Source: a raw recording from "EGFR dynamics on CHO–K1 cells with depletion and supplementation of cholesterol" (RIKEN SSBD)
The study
The authors image single EGFR-GFP spots in the basal membrane of living CHO-K1 (Chinese hamster ovary) cells to examine how membrane cholesterol affects the receptor's lateral diffusion and clustering. The collection has control cells and cells depleted of cholesterol with MbCD for 1 hour, each with and without EGF, and cells given cholesterol back after MbCD, with EGF only. Each movie is a different field, so they are not before-and-after pairs.

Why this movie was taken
It is the control with EGF, with no cholesterol depletion or addition. EGF dose and time are unknown; it was probably added before the clip. Grey shows GFP fluorescence by TIRF, which lights only the membrane facing the glass. A spot on a cell may be one receptor or several unresolved ones; spots outside cells may be background particles. Single panel, 55 µm across (0.072 µm per pixel), 30 frames at 30 per second, about 1 s; scale and rate are as listed by the archive. Frames are spatially smoothed, with no time averaging or bleaching correction. Contrast is fixed within the movie, so brightness cannot be compared between movies. Fine grain and faint lines are probably camera noise.

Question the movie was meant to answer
How are EGFR-GFP spots distributed on EGF-treated control cells, and how do their positions and brightness behave over about one second?

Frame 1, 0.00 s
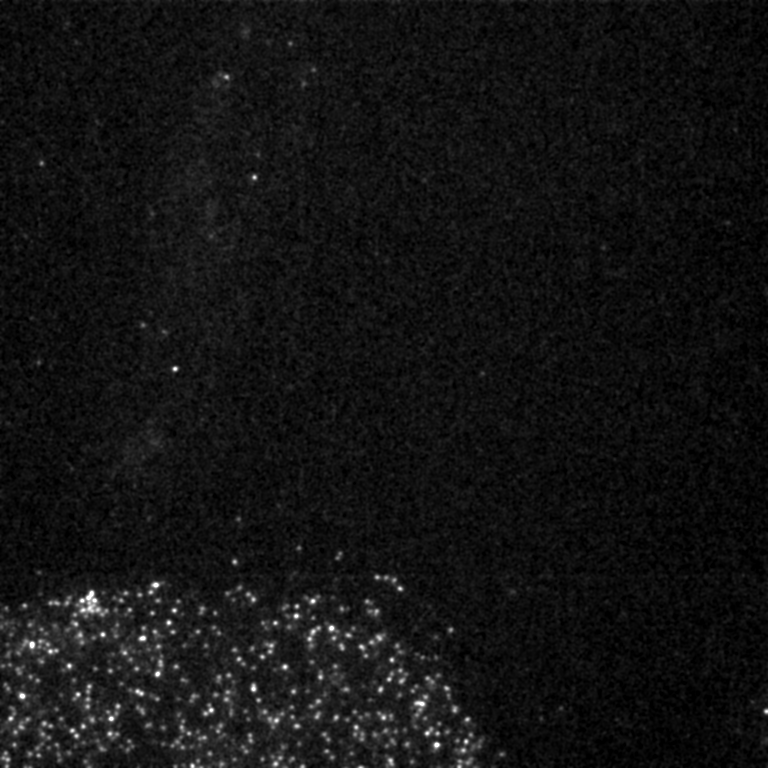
The basal membrane of an EGF-treated CHO-K1 cell holds its EGFR-GFP in hundreds of separate spots, spread across the whole visible footprint and ending at the cell margin. EGFR is a single-pass receptor tyrosine kinase that diffuses in the plane of the membrane. Other work shows that EGF binding favours dimers, in which one kinase activates its partner; the phosphorylated tails then recruit adaptors such as Grb2, and receptors typically slow, cluster and can enter clathrin-coated pits. Cholesterol could influence these steps through membrane order and lipid packing, so this cell, with its cholesterol unaltered, provides the reference for spot movement and brightness.

Spot brightness varies widely between neighbours, consistent with a mixture of receptor numbers per spot, although chance overlap and height above the glass also contribute. Receptors are locally crowded in a tight group near the upper margin, perhaps at a membrane fold, an adhesive protrusion or an endocytic site. The few spots beyond the margin may be receptor on thin processes or just particles on the glass. The faint haze farther out could be a dim or weakly attached neighbouring cell. One frame cannot reveal mobility, nor whether any spot is ligand-bound or active.

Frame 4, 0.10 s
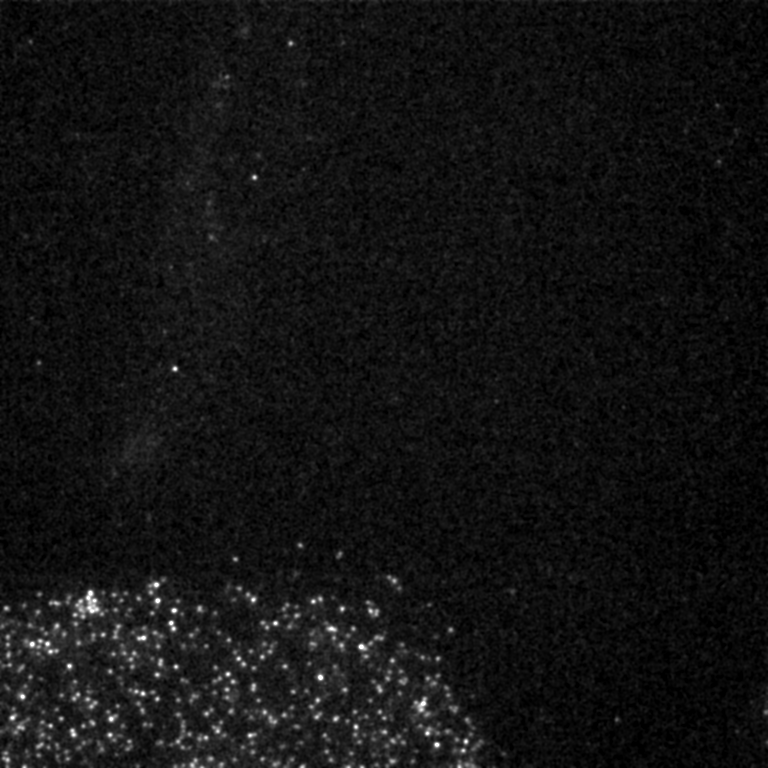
Most receptor spots that can be followed stay close to where they started over this tenth of a second, while their brightness changes more obviously. A receptor diffusing freely at about 0.1 µm²/s, a typical order for membrane proteins, would move roughly 0.2 µm in this time, so short steps fit slow or confined EGFR but do not prove that EGF immobilised it. The crowded group at the margin also persists, which argues against chance overlap of fast-moving receptors.

Within the footprint, a few spots brighten almost in place, while at least one bright spot dims sharply by the end. Fading could be GFP blinking or bleaching, or partners separating; brightening could be recovery from a dark state, receptors joining or membrane settling toward the glass. The short chain at the margin loses some of its spots, with the same ambiguity. The two brightest isolated spots beyond the cell stay fixed, as stuck particles would. None of this shows internalisation.

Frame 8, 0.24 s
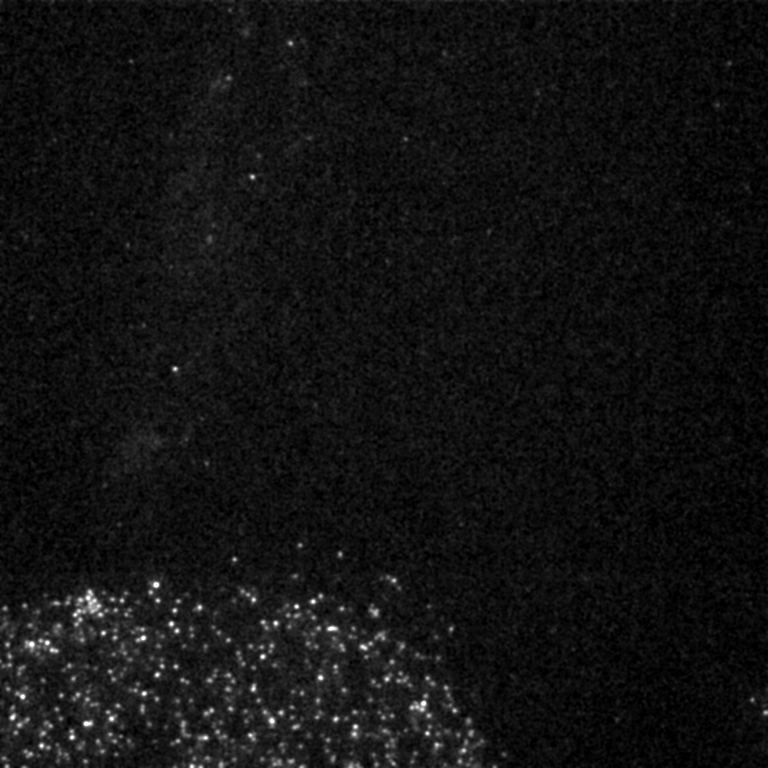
Many EGFR-GFP spots hold their positions for another 0.14 s, so at least part of the receptor population is slow or confined, while brightness changes abruptly. One of the brightest receptor spots inside the footprint stays in place for several frames, then dims sharply in the last. Stepwise loss like this fits GFP bleaching or blinking, though part of a small cluster could also have separated. At the upper margin, one spot brightens early and stays bright, while a neighbour about 1 µm away fades only later. That order argues against simple transfer of receptor from one to the other.

The crowded group persists while its internal pattern flickers, as expected for a lasting crowded site with fluctuating fluorophores.

I must qualify the earlier note: one of the isolated spots beyond the cell fades for two frames and returns almost in place. This suggests blinking by few GFPs, and since it lies beside the haze, it may be receptor on a dim neighbouring cell rather than debris.

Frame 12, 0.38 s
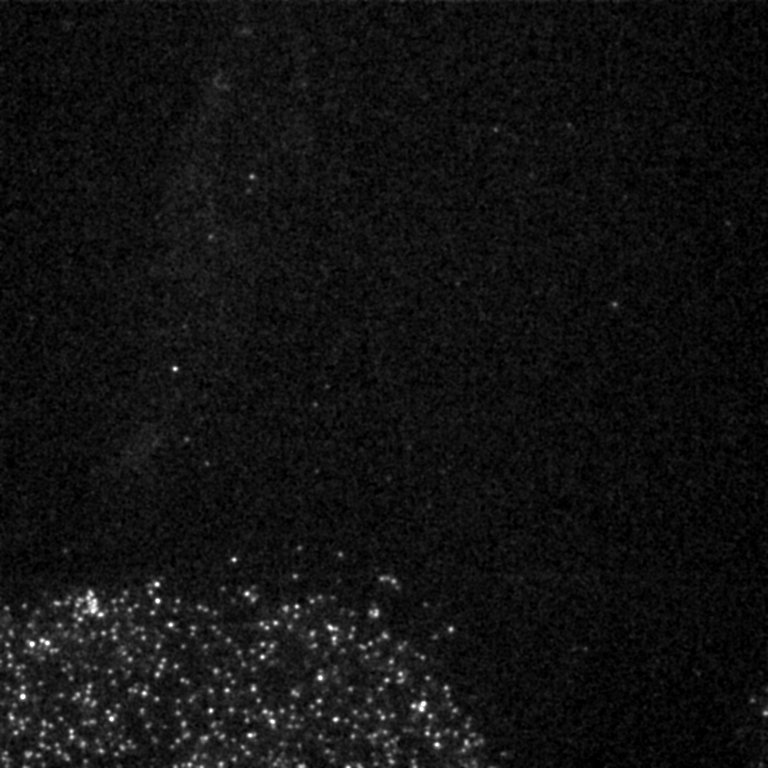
EGFR-GFP in this membrane keeps its overall arrangement while individual spots change brightness. Near the upper margin, the brightest spot dims partly and recovers within two frames before weakening again. A neighbour about 1 µm inward brightens and stays bright without moving toward it, so changing GFP emission, or receptors joining unseen at that site, fits better than exchange between the two.

Farther inside, one bright spot gains a bright companion about 0.8 µm away within a single frame. A receptor splitting off would have needed several µm²/s to get there in 33 ms, far too fast for typical EGFR. A faint emitter was already visible at the companion's position in the preceding frames, and the companion is still there at the end, so a neighbour gaining light is likelier.

The crowded group persists. Its members flicker and its total light falls by about a seventh, with no net shift inward, so receptors are not seen gathering at one side. Beside the haze, a faint spot flares for about two frames and fades in place, and a bright isolated one dips and recovers. Flicker therefore also occurs outside the main footprint, and cannot by itself be read as EGF-driven clustering.

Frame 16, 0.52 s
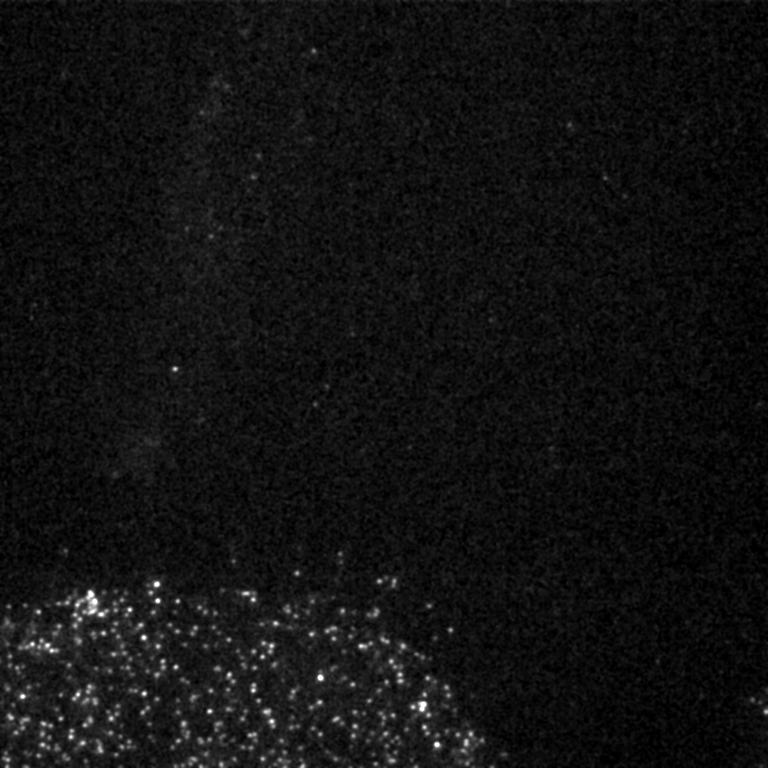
Some EGFR-GFP remains almost immobile in this membrane while a smaller part visibly wanders. Well inside the footprint, two receptor spots brighten over the first frame or two and stay bright, holding position to within about 0.1 µm. Free diffusion at 0.1 µm²/s would typically carry a receptor about 0.24 µm in 0.14 s, so these sites look slow or confined, perhaps by clustering, cytoskeletal barriers or coated pits. By contrast, two moderately bright interior spots travel about 0.4 to 0.5 µm in the same 0.14 s, passing through intermediate positions, as mobile receptors would. About three quarters of the spots visible throughout move less than 0.1 µm, and fewer than one in ten more than 0.3 µm. Dim or crowded receptors that cannot be followed are left out of that count.

At the upper margin, one receptor spot brightens just as its neighbour 1.2 µm away dips, but the neighbour then recovers while the first stays bright. Independent fluorescence changes fit this better than exchange.

Just beyond the margin, a spot drops abruptly and stays faint in place, consistent with some GFPs in a multi-fluorophore spot bleaching or going dark. The crowded group persists, so that receptor-rich site outlasts the flicker of its members.

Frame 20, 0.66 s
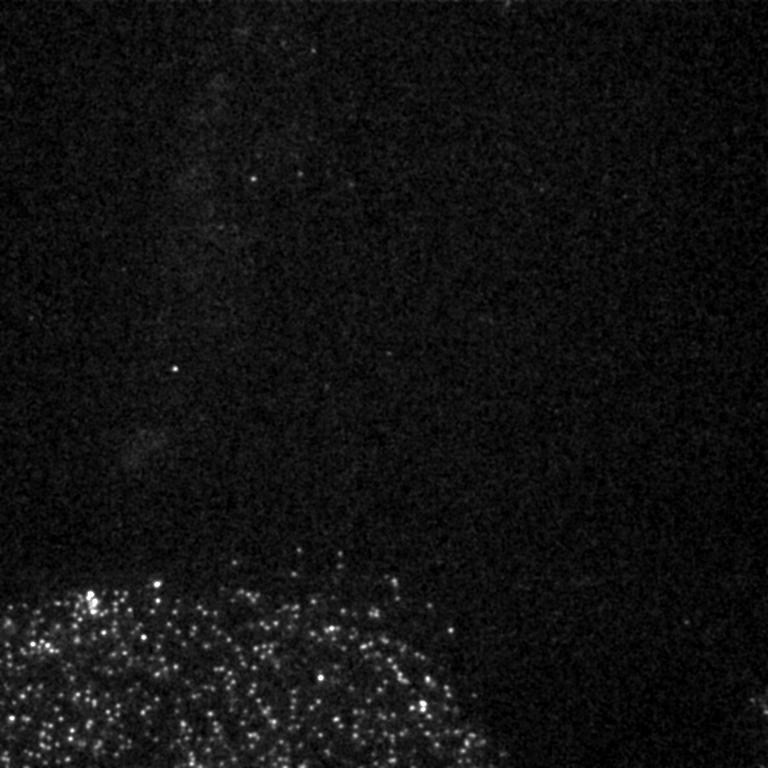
The most stable EGFR-GFP sites remain pinned while fluorescence switches around them. A bright receptor spot well inside the footprint stays within about 0.05 µm of its position in every frame. Staying put that consistently implies movement far slower than 0.1 µm²/s, as in a large cluster, a cytoskeleton-linked complex or a coated pit. Without an EGF-free comparison, the pinning cannot be credited to ligand.

Near the cell's outer edge, another bright spot holds steady until the last frame, then drops abruptly. GFP loss explains this more simply than internalisation, since a deepening vesicle would often fade over many frames, though one step cannot settle it.

Just beyond the margin, one spot flares for a few frames and fades in place, while a neighbour dips and partly recovers. Beside the haze, another brightens and stays lit. Recovery in place favours blinking there, though small height changes on thin processes could contribute. The crowded group persists, its signal concentrating into a tighter column.

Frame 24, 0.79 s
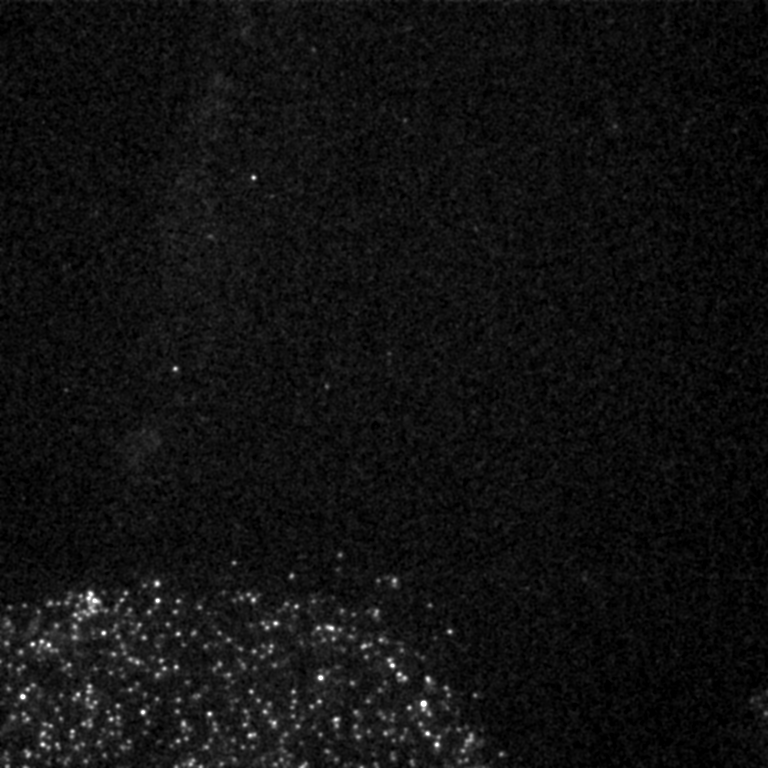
Receptor spots that go dark come back in the same place, which points to GFP switching rather than uptake. The bright spot near the cell's outer edge that had just dropped is fully lit again one frame later, within about 0.03 µm of its position. Permanent bleaching of that signal, or a departing endocytic vesicle, would not restore it there in 33 ms. At the upper margin, the inner spot of the bright pair loses about half its light for two frames and then regains it without moving, while its outer partner dims more gradually. The partner's decline is not matched by a lasting gain elsewhere in the pair.

The crowded group is still present, but its bright column has dimmed by the last frame while fainter spots show up on its inner flank. The tightening I described earlier was therefore probably flicker among GFPs, or small height changes, rather than EGFR gathering into a denser cluster.

Inside the footprint, one bright spot drops within a single frame and does not regain its brightness in this interval, as bleaching or a longer dark state would produce. Deeper in the cell, another brightens abruptly and then holds its place for the last two frames. The most stable interior spot remains pinned. Just beyond the margin, one spot fades over about two frames without returning. Losses and gains both occur, with no clear sign of coordinated clustering or uptake.

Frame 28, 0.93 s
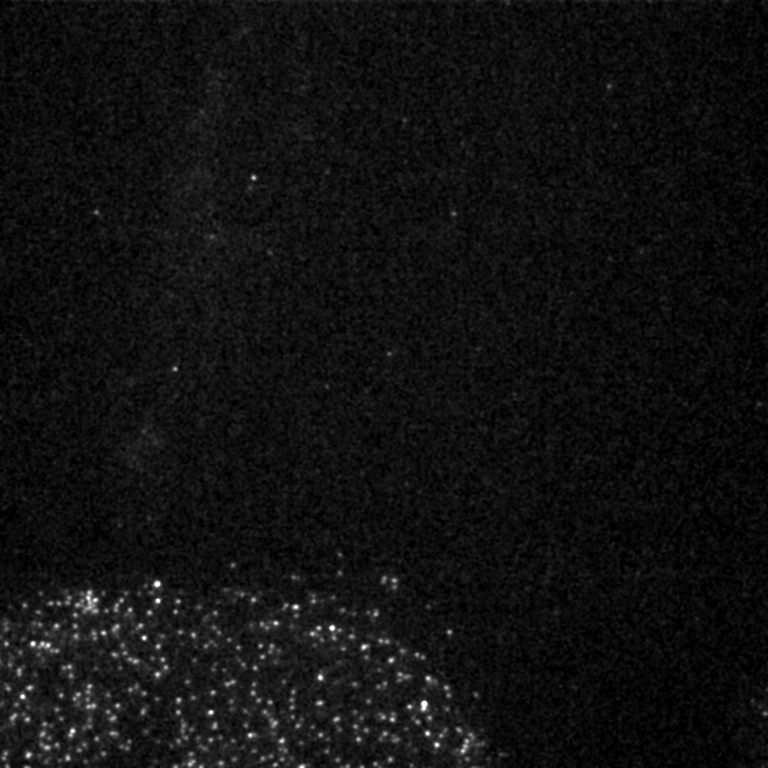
The EGFR-GFP site just at the upper margin gains about a quarter of its light within one frame and keeps it, while a neighbouring spot 1.2 µm inward shows no matching rise, so a general change in illumination or focus is unlikely. Receptors joining a small cluster would produce such a step, but so would local membrane settling toward the glass or GFPs leaving dark states.

Near the cell's outer edge, a bright receptor spot lengthens as a second emitter about 0.4 µm from it brightens in place. Light had already come from that position before, so this is probably a neighbouring receptor site regaining brightness close to the resolution limit, rather than one cluster splitting or two merging. The most stable interior spot remains pinned. The crowded group persists but loses its brightest members by the last frame, again consistent with flicker rather than progressive clustering.

Far from the cell, several faint spots appear on or near the glass and stay in place for one to three frames, and one bright isolated spot partly dims. Some on-off signal therefore arises without any clear membrane, a warning against reading every new spot on the cell as receptor recruitment.

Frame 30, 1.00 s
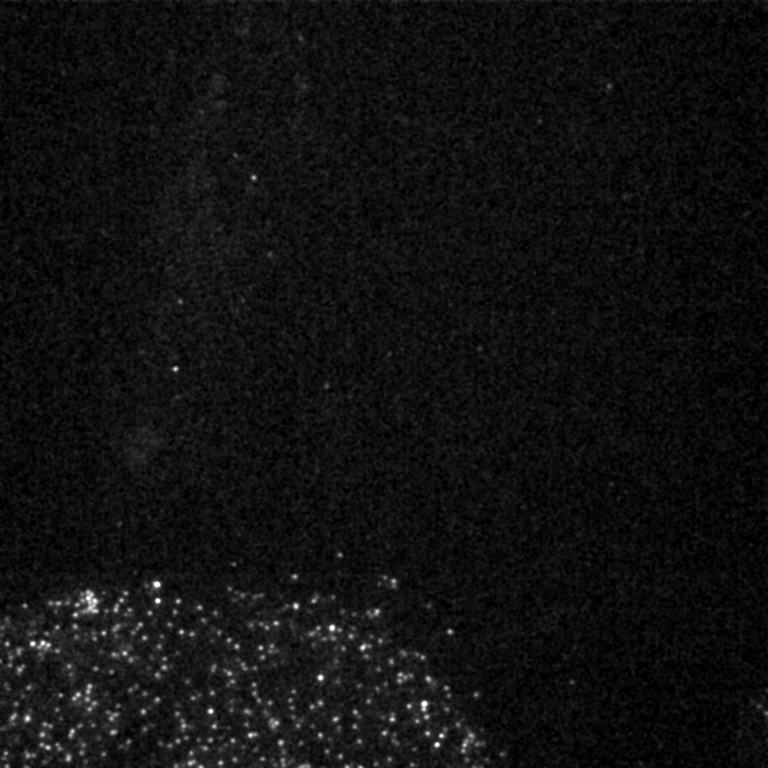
The crowded EGFR-GFP site regains bright members within one frame and keeps most of that light to the end. The loss in my last note was therefore temporary, as expected of GFP flicker or small height changes at a lasting receptor-rich site rather than a cluster dispersing. Its total light is still about a fifth below the level at the start, but the whole footprint has faded by a similar amount, so gradual bleaching can account for that.

Receptors elsewhere follow the same rule. The most stable interior spot and the pair 1.2 µm apart at the margin hold position, while one interior spot brightens for a frame and then dims in place, and another is nearly lost in the last frame. The lengthened spot near the outer edge dims but still shows two closely spaced emitters, supporting neighbouring receptors over a completed merger.

Away from the cell, several faint spots vanish within a frame, and a bright isolated one dips and recovers.

Over this second, the brighter receptor sites are mostly slow or confined, with fluctuating brightness, and a minority visibly wander. Faster, dimmer receptors could still escape tracking, and neither EGF's contribution nor cholesterol's can be judged from this field alone.

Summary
EGFR is a membrane receptor kinase whose signalling depends on receptors meeting in the plane of the membrane. In other work on CHO cells, EGF slowed mobile EGFR-GFP from about 0.11 to 0.07 µm²/s [PMC6650801], and single EGFRs switched between free, confined and immobile states, the immobile ones tending to gather in coated pits [PMC4648588]. Here EGFR-GFP occupies hundreds of separate spots in one basal footprint, and that arrangement broadly persists from 0.00 to 1.00 s. Many brighter sites hold position while their brightness changes, often within one frame. One interior site is present from the start, bright by 0.07 s, and stays within about 0.05 µm through 1.00 s. At the upper margin, a second site 1.2 µm inward from the first is bright by 0.07 s, dims at 0.69 to 0.72 s and is bright again at 0.76 s without moving. A minority of spots wander; two travel about 0.4 to 0.5 µm between 0.38 and 0.52 s. The crowded group nearby dims and partly recovers between 0.79 and 1.00 s without dispersing. Footprint fluorescence falls by about a fifth over the second, with fewer bright spots at the end. The EGF-free control fades by a similar amount, so GFP bleaching is the likeliest cause. Internalisation, receptor activation and true cluster growth or breakup were not shown.

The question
The movie answers this largely. Distribution is clear: at 0.00 s EGFR-GFP spots cover the footprint with uneven brightness, the most conspicuous crowded group lies at the upper margin, and few spots lie beyond it. Position is answered for isolated spots that could be followed for 0.23 s: about 60% shift less than 0.1 µm and about 10% more than 0.3 µm. Dim, crowded or very fast receptors drop out of that count, so the true mobile share is probably larger. Brightness fluctuates in both directions, often stepwise. Recovery in the same place within 33 to 100 ms favours GFP switching at several sites, but receptor exchange and height changes cannot be excluded elsewhere. In the matching EGF-free control, about 40% of followed spots shift less than 0.1 µm and about a quarter more than 0.3 µm. Slower receptors here fit an EGF effect, but with one field per condition, cell-to-cell differences could also explain this. This field alone says nothing about what cholesterol contributes.

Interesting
1. The crowded receptor site at the margin lasts the whole second while its members flicker, and its light declines no faster than the rest of the footprint. It could be a fold, an adhesive protrusion or an endocytic site. Persistence is certain; identity is a guess. Imaging with a membrane dye, paxillin and clathrin markers, over minutes, would test this.

2. Some sites go dark and return in exactly the same place: one near the outer edge is weak at 0.66 s and bright at 0.69 s, and the inner site of the margin pair is weak at 0.69 to 0.72 s and bright at 0.76 s. The membrane may contain lasting docking sites, or the same receptors may simply blink. I am confident of the return, and think blinking likelier at this speed. Two-colour single-molecule labelling with photostable dyes, with clathrin or actin perturbation, would separate these.

3. Beside the faint haze beyond the cell, a bright spot is weak at 0.52 s and bright again at 0.79 s in place. It may be few-GFP receptor on a dim neighbouring cell, or a GFP-bearing fragment on the glass. Confidence is low. A membrane stain, and imaging bare glass and untransfected cells, would help.

